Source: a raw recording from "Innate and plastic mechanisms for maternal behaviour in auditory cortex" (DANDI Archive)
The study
Mouse pups away from the nest emit ultrasonic distress calls, and virgin females can learn to retrieve them while co-housed with a mother and litter. The authors imaged calcium in excitatory or inhibitory neurons of female auditory cortex during tones, pup calls and tempo-morphed calls, asking how much call sensitivity is innate and how pup experience and oxytocin shape it.

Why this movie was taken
It is one of many recordings, here the baseline of a virgin female (NV43, C57BL/6) before co-housing; the same mouse was also imaged at later stages. Frequency sweeps were played; the session label reads 64k to 12k with 150 ms interval, but sound times are not stored. In vivo two-photon imaging of a calcium indicator (type not recorded) in excitatory neurons; a cell brightens as calcium rises with firing. One grey panel, about 0.26 s per frame, 59.14 s, cut from a longer recording (raw frames 76-309 of 420). A 3-frame running mean (0.8 s) and slight smoothing blur fast events; contrast is fixed; motion and bleaching are uncorrected. Scale, depth and wakefulness are not given. The excerpt was not chosen for its content and may be uneventful.

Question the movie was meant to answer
Do excitatory neurons in a pup-naive female's auditory cortex change their calcium signal while frequency sweeps are played, and if so which cells and when?

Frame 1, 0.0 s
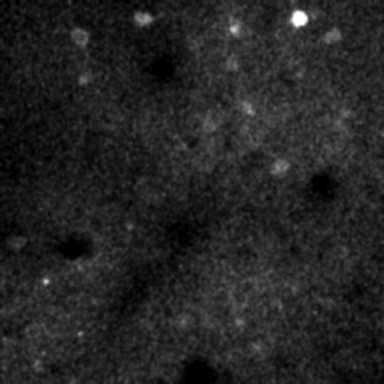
Excitatory neurons of auditory cortex carry sound information as sparse bursts of spikes. Each spike opens voltage-gated calcium channels, and the calcium that enters binds the indicator and brightens the soma, then is pumped out more slowly, so even brief firing typically leaves a signal lasting from a fraction of a second to seconds. Frequency sweeps engage cells according to their tuned frequencies and, in some, sweep direction, with local inhibition known from other work to sharpen that choice. The test here is which cells respond in a female without pup experience.

At this moment only a handful of somata stand out from a dim neuropil, the mesh of labelled dendrites and axons whose pooled calcium gives the diffuse haze. One soma shows a paler rim around a dimmer centre, as expected when indicator stays out of the nucleus. Another is uniformly filled and far brighter than its neighbours; it could be firing strongly, but heavy expression or indicator in the nucleus of a stressed cell is as likely. Small bright points are probably processes crossing the plane. The round dark gaps are probably blood vessels, which hold no indicator, and the oblique dark band a vessel or its shadow. One frame cannot separate resting brightness from activity, so this is the baseline for comparison.

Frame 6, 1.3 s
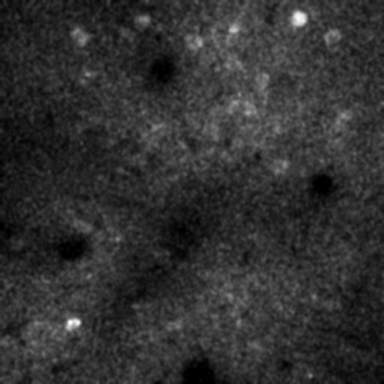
Excitatory neurons and their neuropil are entering a shared bout of activity. From about 0.8 s the haze of dendrites and axons brightens across the field while vessel interiors stay dark, so the added light comes from indicator-filled tissue. A soma near the upper vessel and a faint one toward the right edge rise with it, and a compact two-lobed body at the lower left goes from barely visible to the display's ceiling within about half a second. Calcium loading many fine processes under common synaptic drive would do this while few somata spike hard. A sweep could supply that drive, but so could a spontaneous volley; without sound times, neither can be chosen.

Other cells go the opposite way: the brightest soma and another along the upper edge dim, continuing declines that began about when the haze rose or earlier, as calcium would while clearing after firing. The small gaps and steady somata keep their places, and nearly all the tissue gains light, whereas tissue sliding through the focal plane should trade bright structures for dim ones. Displacement is therefore an unlikely main cause.

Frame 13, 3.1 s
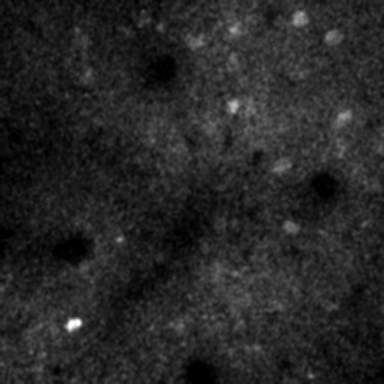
The shared bout crests and clears. The neuropil haze peaks near 1.8 s at roughly 58% above rest, falls halfway by about 2.6 s and is almost back by 3.1 s, as pooled calcium would once common drive stops. The lower-left body outlasts it, staying at the display's ceiling, which suggests continued spiking or slower clearance from a heavily loaded compartment. A cell in the upper cluster and one below the right vessel brighten only from about 2.6 s, so some neurons probably fire after the common drive. The upper-left soma fades, probably clearing earlier calcium.

The left and right vessels widen as the haze falls, while the small gaps and steady somata keep their places. In awake mice, sensory stimulation dilates penetrating arterioles within a few seconds (PMC9780254), so this is probably functional hyperaemia, blood supply following neuronal activity. A slight change of depth could add to it, but would not explain a gain of light nearly everywhere in the tissue.

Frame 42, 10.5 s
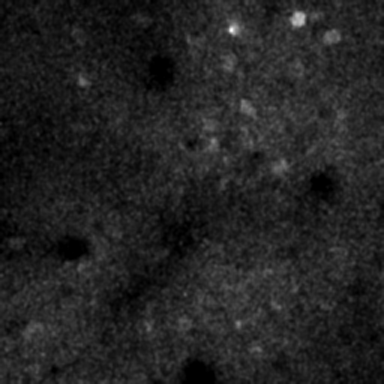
A local group of about ten excitatory neurons fires in a near-synchronous volley, roughly 3 s after the haze began to rise. A small soma low in the group starts at about 3.8 s, a body beneath it at 4.1 s, and the soma right of the small gap at 4.4 s. A cell on the gap's left, a ring-shaped soma nearer the upper edge, one of the cluster pair, the soma above the gap cell and three cells on the upper edge follow by about 5.1 s. The neuropil around them brightens briefly too, which suits recurrent or shared drive confined to this neighbourhood rather than the whole field.

The neurons then part company. The soma right of the gap stays at the display's ceiling from about 5 to 6.7 s and fades to a faint ring, as a burst followed by slower calcium clearance would. Two upper-edge cells stay bright longer, and an upper-left soma fires on its own from 7.7 s, peaking near 8.4 s. A late response to a sound, recurrent spread or spontaneous firing could each produce the volley.

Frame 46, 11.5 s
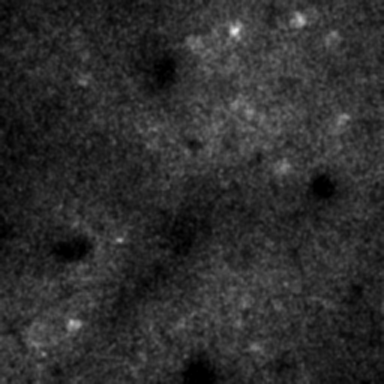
Excitatory neurons enter a second shared bout about 10 s after the first. From about 11.0 s the haze of dendrites and axons brightens across the field, most strongly around the upper cluster, while vessel interiors stay dark, so the added light comes from indicator-filled tissue. Calcium entering many fine processes under common synaptic drive fits best.

The same neurons answer again. Somata beside the upper vessel and toward the right edge rise with the haze, and the compact lower-left body brightens abruptly at 11.5 s, as it did in the first bout. Repeated recruitment of one set of cells suggests that a common input prefers them. The ring-shaped soma beside the small gap keeps its signal but is masked as the neuropil around it brightens, and the two upper-edge neurons follow their own courses.

The pairing of a field-wide rise with the same cells suggests a recurring trigger, which could be a sound or a bout of arousal; neither is recorded.

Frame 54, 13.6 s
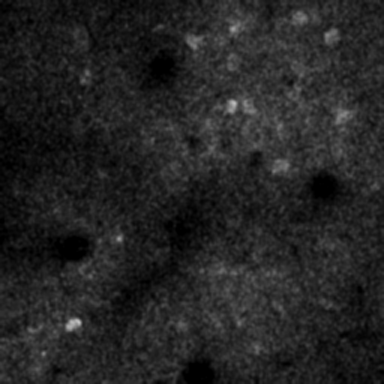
The second shared bout crests near 12.1 s, slightly weaker than the first, and clears to rest by about 13.6 s, as pooled calcium would once common drive stopped.

Individual cells keep the order they had before. The two-lobed lower-left body peaks at 12.3-12.5 s and fades within about a second, whereas the left soma of the cluster pair rises from 12.5 s, peaks near 13.3 s and is joined by its paler neighbour. In the first bout this soma also peaked about 1.5 s after the haze, so it is probably a neuron with a reproducibly late response, through slower synaptic drive, release from inhibition or a later part of the stimulus. A faint ring-shaped soma also becomes visible above the pair as the haze thins.

The left and right vessels widen again as the haze falls, while the soma beside the right vessel barely changes. That repeats the earlier sequence of activity followed by probable arteriole dilation, and argues against the tissue leaving the plane.

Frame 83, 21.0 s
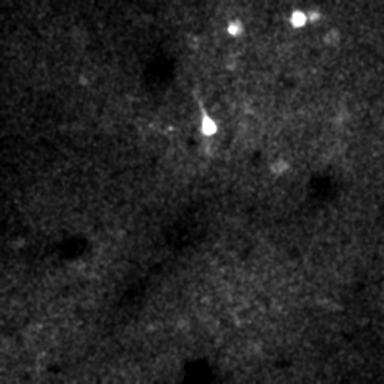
Single excitatory neurons are now firing hard while most of the tissue stays quiet. The right soma on the upper edge jumps from dim to very bright between 13.8 and 14.6 s, about 3 s after the second haze began, with a thin dendrite showing at onset. It is still bright at 21.0 s, which probably reflects repeated bursts, since one burst should have decayed, although clipped brightness hides any partial decay. The left upper-edge soma and a small body beside the right one climb later, mainly after 18.4 s. The teardrop soma brightens slowly from 18.4 s, is a bright ring at 19.7 s and a filled teardrop by 21.0 s, with calcium also lighting its proximal dendrite, as back-propagating spikes would do.

Vessels and landmarks hold and the haze barely rises, so motion is an unlikely cause. The upper-edge pair was also active around 5-8 s. The teardrop cell took only a small part then; the strong signal beside the gap came from its neighbour just below. Partly different cells therefore dominate at different times. Shared sweep preference or high spontaneous excitability could explain this.

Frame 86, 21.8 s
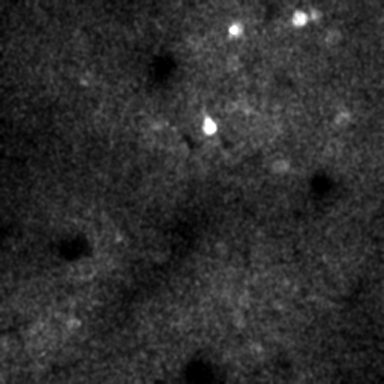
Excitatory neurons and their neuropil are entering a third shared bout. From about 21.2 s the mesh of dendrites and axons brightens across the field, a soma toward the right edge rises with it, and the lower-left body is just becoming visible, as in the earlier bouts.

The teardrop soma was already active and stays at the display's ceiling, so its calcium is probably still high, yet its dendrite and a faint process below it fade within about 0.5 s. Thin dendrites can clear calcium faster than somata because they have more membrane for their volume, and the brighter neuropil also hides them. The right upper-edge soma begins to decline after its long bright period while the left one holds, so the two are not following one change of depth.

The bouts begin near 1, 11 and 21 s. Such even spacing makes a regular trigger, probably the sweep presentations, more plausible than random arousal, although sound times are needed to show it.

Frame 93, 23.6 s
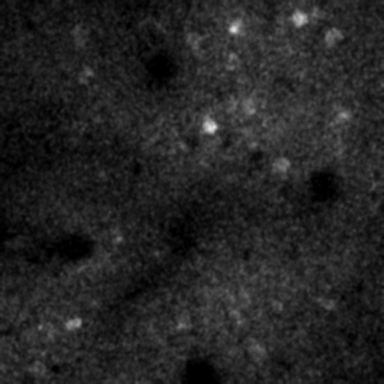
The recurrently active neurons lose their signal, probably because calcium is being cleared after firing slows. The teardrop soma stays near the display's ceiling until about 22.3 s, then declines smoothly to a moderately bright, uneven body by 23.6 s. The right upper-edge soma had begun to fall earlier, and the left one follows only after about 22.3 s. These different starting times suit separate ends of firing better than one change of depth, although recruited inhibition could also quieten neighbouring cells.

The haze crests near 22.3 s and sinks to rest by 23.6 s. The lower-left body peaks around 22.5-23.0 s but more weakly than in the first two bouts, and the left soma of the cluster pair, late each time, rises only modestly. Weaker repeats suggest adaptation of the driven response. The left and right vessels enlarge as the haze falls, again probably arteriole dilation following the activity, while the small gaps near the teardrop cell stand out where its glow has faded.

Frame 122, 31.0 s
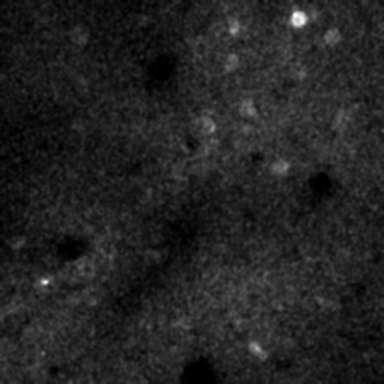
Excitatory neurons are active again while the wider neuropil stays quiet. The teardrop soma loses most of its signal by 24.8 s and ends as a faint ring, as expected once firing stops and calcium is pumped out. About 5 s after the third haze began, a small group fires together: the right soma of the cluster pair, the soma below the teardrop, another low in the group and the body beneath them all rise near 26.1 s and peak near 26.6 s. Most of these took part in the volley near 5 s, and the vessels hold their outlines, so shared drive is likelier than a change of plane. The late-responding left soma of the pair does not join, so the two neighbours are driven differently.

The right upper-edge soma dims until 26.9 s, jumps to a small peak near 28.3 s, sags, and climbs again by 31.0 s, probably through renewed bursts. Near the lower vessel an elongated body flares around 29.7-30.0 s and has partly faded by 31.0 s, consistent with a brief transient. A compact spot below the left vessel lights from about 30 s and could be a process. A fourth bout is not yet evident.

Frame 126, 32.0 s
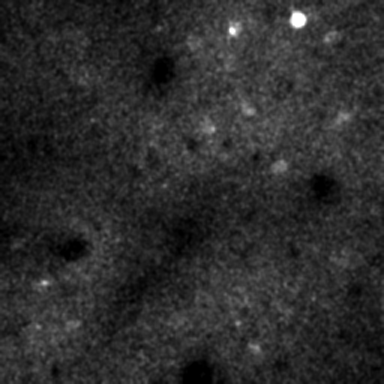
Excitatory neurons and neuropil are entering a fourth shared bout. The haze of dendrites and axons rises from about 31.2-31.5 s, and somata beside the upper vessel and toward the right edge rise with it as before. Onsets near 1, 11, 21 and 31 s now make a regular trigger, probably the stimulus cycle, much likelier than random arousal.

Three neurons fire just ahead of it. The right upper-edge soma fills from a bright ring to the display's ceiling by 31.5 s, the left one nearly doubles in brightness by 31.7 s, and the teardrop soma brightens briefly with a peak at 31.5 s; all three begin before the haze has risen far. They could be spontaneously active, or be early members of the driven response. Their different later courses, with the teardrop cell falling while the upper-edge pair stays bright, fit separate firing. The elongated body near the lower vessel keeps fading, continuing its earlier decay.

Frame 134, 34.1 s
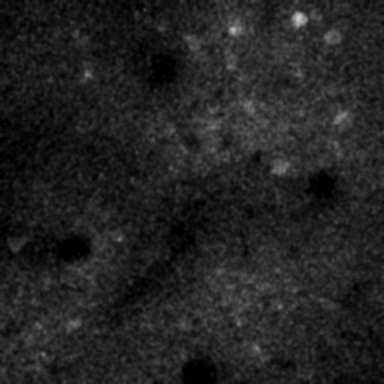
The fourth shared bout is ending. The neuropil haze crests near 32.5 s, falls halfway by 33.3 s and sinks by 33.8-34.1 s, as pooled calcium would if common drive had ended. A thin curved process shows at the lower right as it fades. The left and right vessels widen through this fall and are near their widest at 34.1 s, the same activity-then-dilation order as before.

The lower-left body peaks at 32.8-33.0 s, about 1.5 s after the haze began, and fades within a second. Four repeats at nearly this delay make it a time-locked response, and its peak has shrunk from the display's ceiling in the first two bouts to about half that now. The left cluster soma, which peaked late in the first two bouts, now barely rises. Both point to adaptation across repeats, since resting brightness has dropped only slightly.

The right upper-edge neuron stays at the display's ceiling until about 32.3 s, then declines smoothly yet remains among the brightest, probably clearing calcium after its renewed firing.

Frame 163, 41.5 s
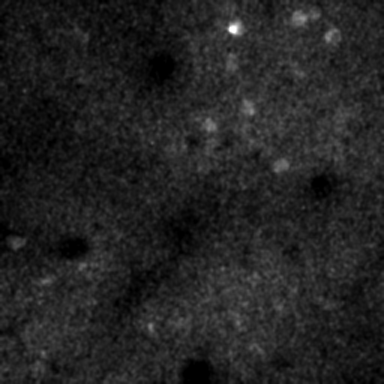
Excitatory neurons fire again over quiet neuropil, starting about 3-4 s after the fourth haze began. The body left of the left vessel lights with short dendrites from 34.3 s, peaks by about 34.8 s and fades over some 5 s. The teardrop soma and the ring-shaped soma just below it rise together from about 35.1 s and peak near 36 s, the teardrop far more strongly, then fade as a spike burst followed by calcium clearance would. Neighbours recruited together suit shared local drive. The teardrop cell has also been strong near 21 s and briefly active at 31.5 s, so it does not keep one fixed delay.

On the upper edge, the right neuron and its small neighbour brighten together near 36.6-37 s, then decline, while the left neuron climbs to the display's ceiling by about 39.7 s. The teardrop soma gives a smaller second transient near 39.4 s, and a small spot at the lower left, probably a process, flashes near 40 s. Such separate schedules favour individual firing over a depth shift. A fifth bout is not yet evident.

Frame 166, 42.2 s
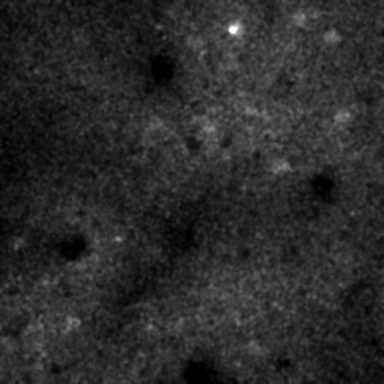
Excitatory neurons and their neuropil are entering a fifth shared bout, on schedule about 10 s after the fourth. From about 41.7 s the haze of dendrites and axons brightens across the field while vessel interiors stay dark, a soma toward the right edge rises, and the lower-left body begins to show by 42.2 s. The spot right of the left vessel lights at the same moment, as it has in each earlier bout, so it is probably a process of a neuron that answers the same trigger. The punctual recurrence fits an external cycle, most probably the sounds.

Neurons that were active before the bout are not all lost. The right upper-edge soma and the body left of the left vessel continue their decline, while the somata above the small gaps keep nearly the same signal but merge with the brighter neuropil around them. The left upper-edge neuron's core stays at the display's ceiling, so its calcium is probably still high, though clipping could hide a moderate loss.

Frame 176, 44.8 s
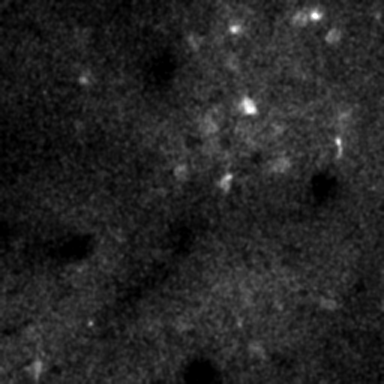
The fifth shared bout gives way to a brief, sparse volley. The neuropil haze crests near 42.8 s and sinks by 44.0 s, while the lower-left body peaks at 42.8-43.0 s and fades, repeating the earlier order at a smaller size. The left and right vessels widen as before, probably through arteriole dilation.

The right neuron of the cluster pair then climbs from barely visible at 44.0 s to the display's ceiling at 44.8 s. A compact spot beside the right upper-edge soma rises with it, a body below the small gaps follows within about 0.3 s, and a thin process above the right vessel from 44.5 s. The soma beside the right vessel stays steady, so calcium entry from spiking is likelier than motion. The volley starts a little over 2 s after the haze began, and both the cluster neuron and the body below the gaps also took part near 5 and 26.6 s.

A delayed response to sound, recurrent spread or a spontaneous volley could recruit these few cells with little rise in the haze. Meanwhile the left upper-edge neuron dims, probably clearing calcium.

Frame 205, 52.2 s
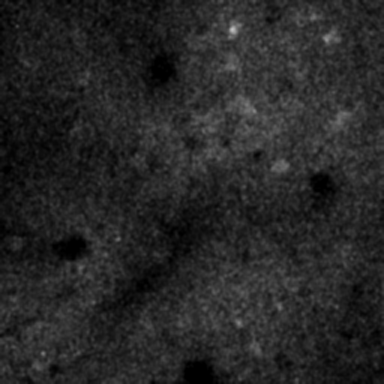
The small group of neurons that fired together near 44.8 s now falls quiet, and each clears calcium at its own pace. The thin process above the right vessel drops to half in about 0.8 s, the cluster neuron in about 1 s with a faint tail until about 50.9 s, and the body below the small gaps in about 1.5 s. The spot beside the right upper-edge soma is slowest, near 2.8 s. The soma beside the right vessel stays nearly steady, so calcium extrusion explains these losses better than a change of plane. Faster clearance is expected in a thin process with more membrane per volume, but differing spike numbers could also stagger the decays.

The left upper-edge neuron reactivates most clearly: it dims by 46.1 s, peaks near 47.6 s and again near 50.7 s, probably through renewed bursts. Its right-hand neighbour brightens modestly around 46.3 s, and a small spot below the left vessel near 48 s. By 52.2 s the left neuron has dimmed, while the neuropil haze rises and the soma toward the right edge brightens. A sixth shared bout is beginning, again about 10 s after the last.

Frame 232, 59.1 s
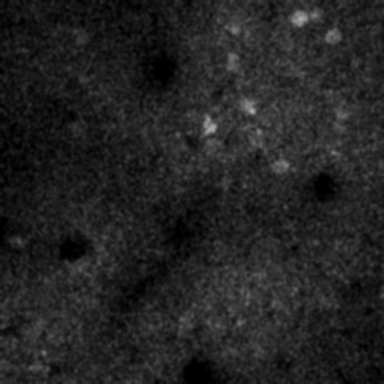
Excitatory neurons produce another strong local volley once the sixth shared bout ends. The neuropil haze crests near 53.0 s, the weakest of the six, and sinks by 54.5 s; the lower-left body shows only faintly, so its response has adapted further. The right upper-edge neuron rises first, near 55.3 s. The teardrop soma follows at 55.6 s with the small upper-edge neighbour, and reaches the display's ceiling by about 55.8 s with calcium in its proximal dendrite. Two somata to its right, the one just below it and a body farther down join by 56.1 s and peak near 56.6 s.

The steady soma beside the right vessel and the small gaps hold, so spiking explains this better than displacement. The volley begins about 3.3 s after the haze onset and repeats the neighbourhood and delay of the one near 5 s, which involved more cells. The half-second lag of the second group could reflect spread through recurrent excitation or different tuning. Most cells fade by 59.1 s, probably clearing calcium.

Overall, a regular field-wide response with one set of followers and a later, more variable local volley recurred in this pup-naive female. Without sound times neither can be assigned to sweeps.

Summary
Excitatory neurons of auditory cortex take in calcium when they spike and then pump it out, so indicator brightness follows recent firing with a lag. Two patterns recur here. First, neuropil brightens across the field near 1, 11, 21, 31.5, 41.7 and 52 s, peaking 10.2-10.3 s apart and clearing within about 3 s. A fixed set of cells follows each rise, including the lower-left body and somata by the upper vessel and right edge. The rise shrinks from roughly 58% to 36% above rest, and the lower-left body fades far more, which suggests adaptation because resting brightness drops little. The tissue moves by less than a tenth of a soma's width. The left and right vessels widen 1-2.5 s after each peak, probably arteriole dilation following activity (known in awake mice, PMC9780254).

Second, a sparse group around the small gaps and upper edge fires later. About ten cells join at 3.8-5.1 s and smaller sets near 14.3, 26.1, 35-36.5, 44.0-44.5 and 55.3-56.1 s, mostly 2.5-5 s after a haze onset.

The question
Yes in part. Excitatory neurons in this pup-naive female clearly changed their calcium signal. The clearest single cells are the soma just below the teardrop (5-6.7 s), the teardrop soma (20-22.3, 36.1 and 56.1 s), the two upper-edge neurons (14.6-21, 31.5 and 39.7 s) and the right cluster neuron (26.6, 44.8 and 56.6 s). The field-wide rises and their follower cells are the best candidates for sweep responses, since arousal would hardly recur so punctually. In another session of this mouse, with tones, the haze rose in unequal steps on a grid of about 5 s, as a stimulus schedule with some tones more effective might give. Proof still needs sound times, and one baseline recording cannot show an effect of pup experience.

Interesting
1. The neuropil answers a regular cycle while few somata follow it. Common synaptic input to many fine processes would do this. Sounds can also evoke small stereotyped body movements that drive cortex (shown for visual cortex, PMC9905016). The rhythm is certain, its cause probable. Stimulus times with body video would separate sound from movement.

2. The follower cells weaken at different rates: the lower-left body loses about three quarters of its response over six repeats, and the late left cluster soma nearly all by the fourth, while a process by the left vessel keeps most of its own. Cell-specific adaptation is likely, though a slow drift in depth could mimic some of it. Changing the interval or inserting a novel sweep would test it.

3. A local volley follows each field-wide rise after seconds, with changing membership. It could be a response to the end of a sound train, recurrent spread or rebound after inhibition. Offset responses with network-like structure are known in awake mouse auditory cortex (PMC8057817), but the train's length here is unknown. Six repeats make the delay fairly convincing, although upper-edge and teardrop cells also fire at other times. Varying the train's duration, and silencing local interneurons, would distinguish these.

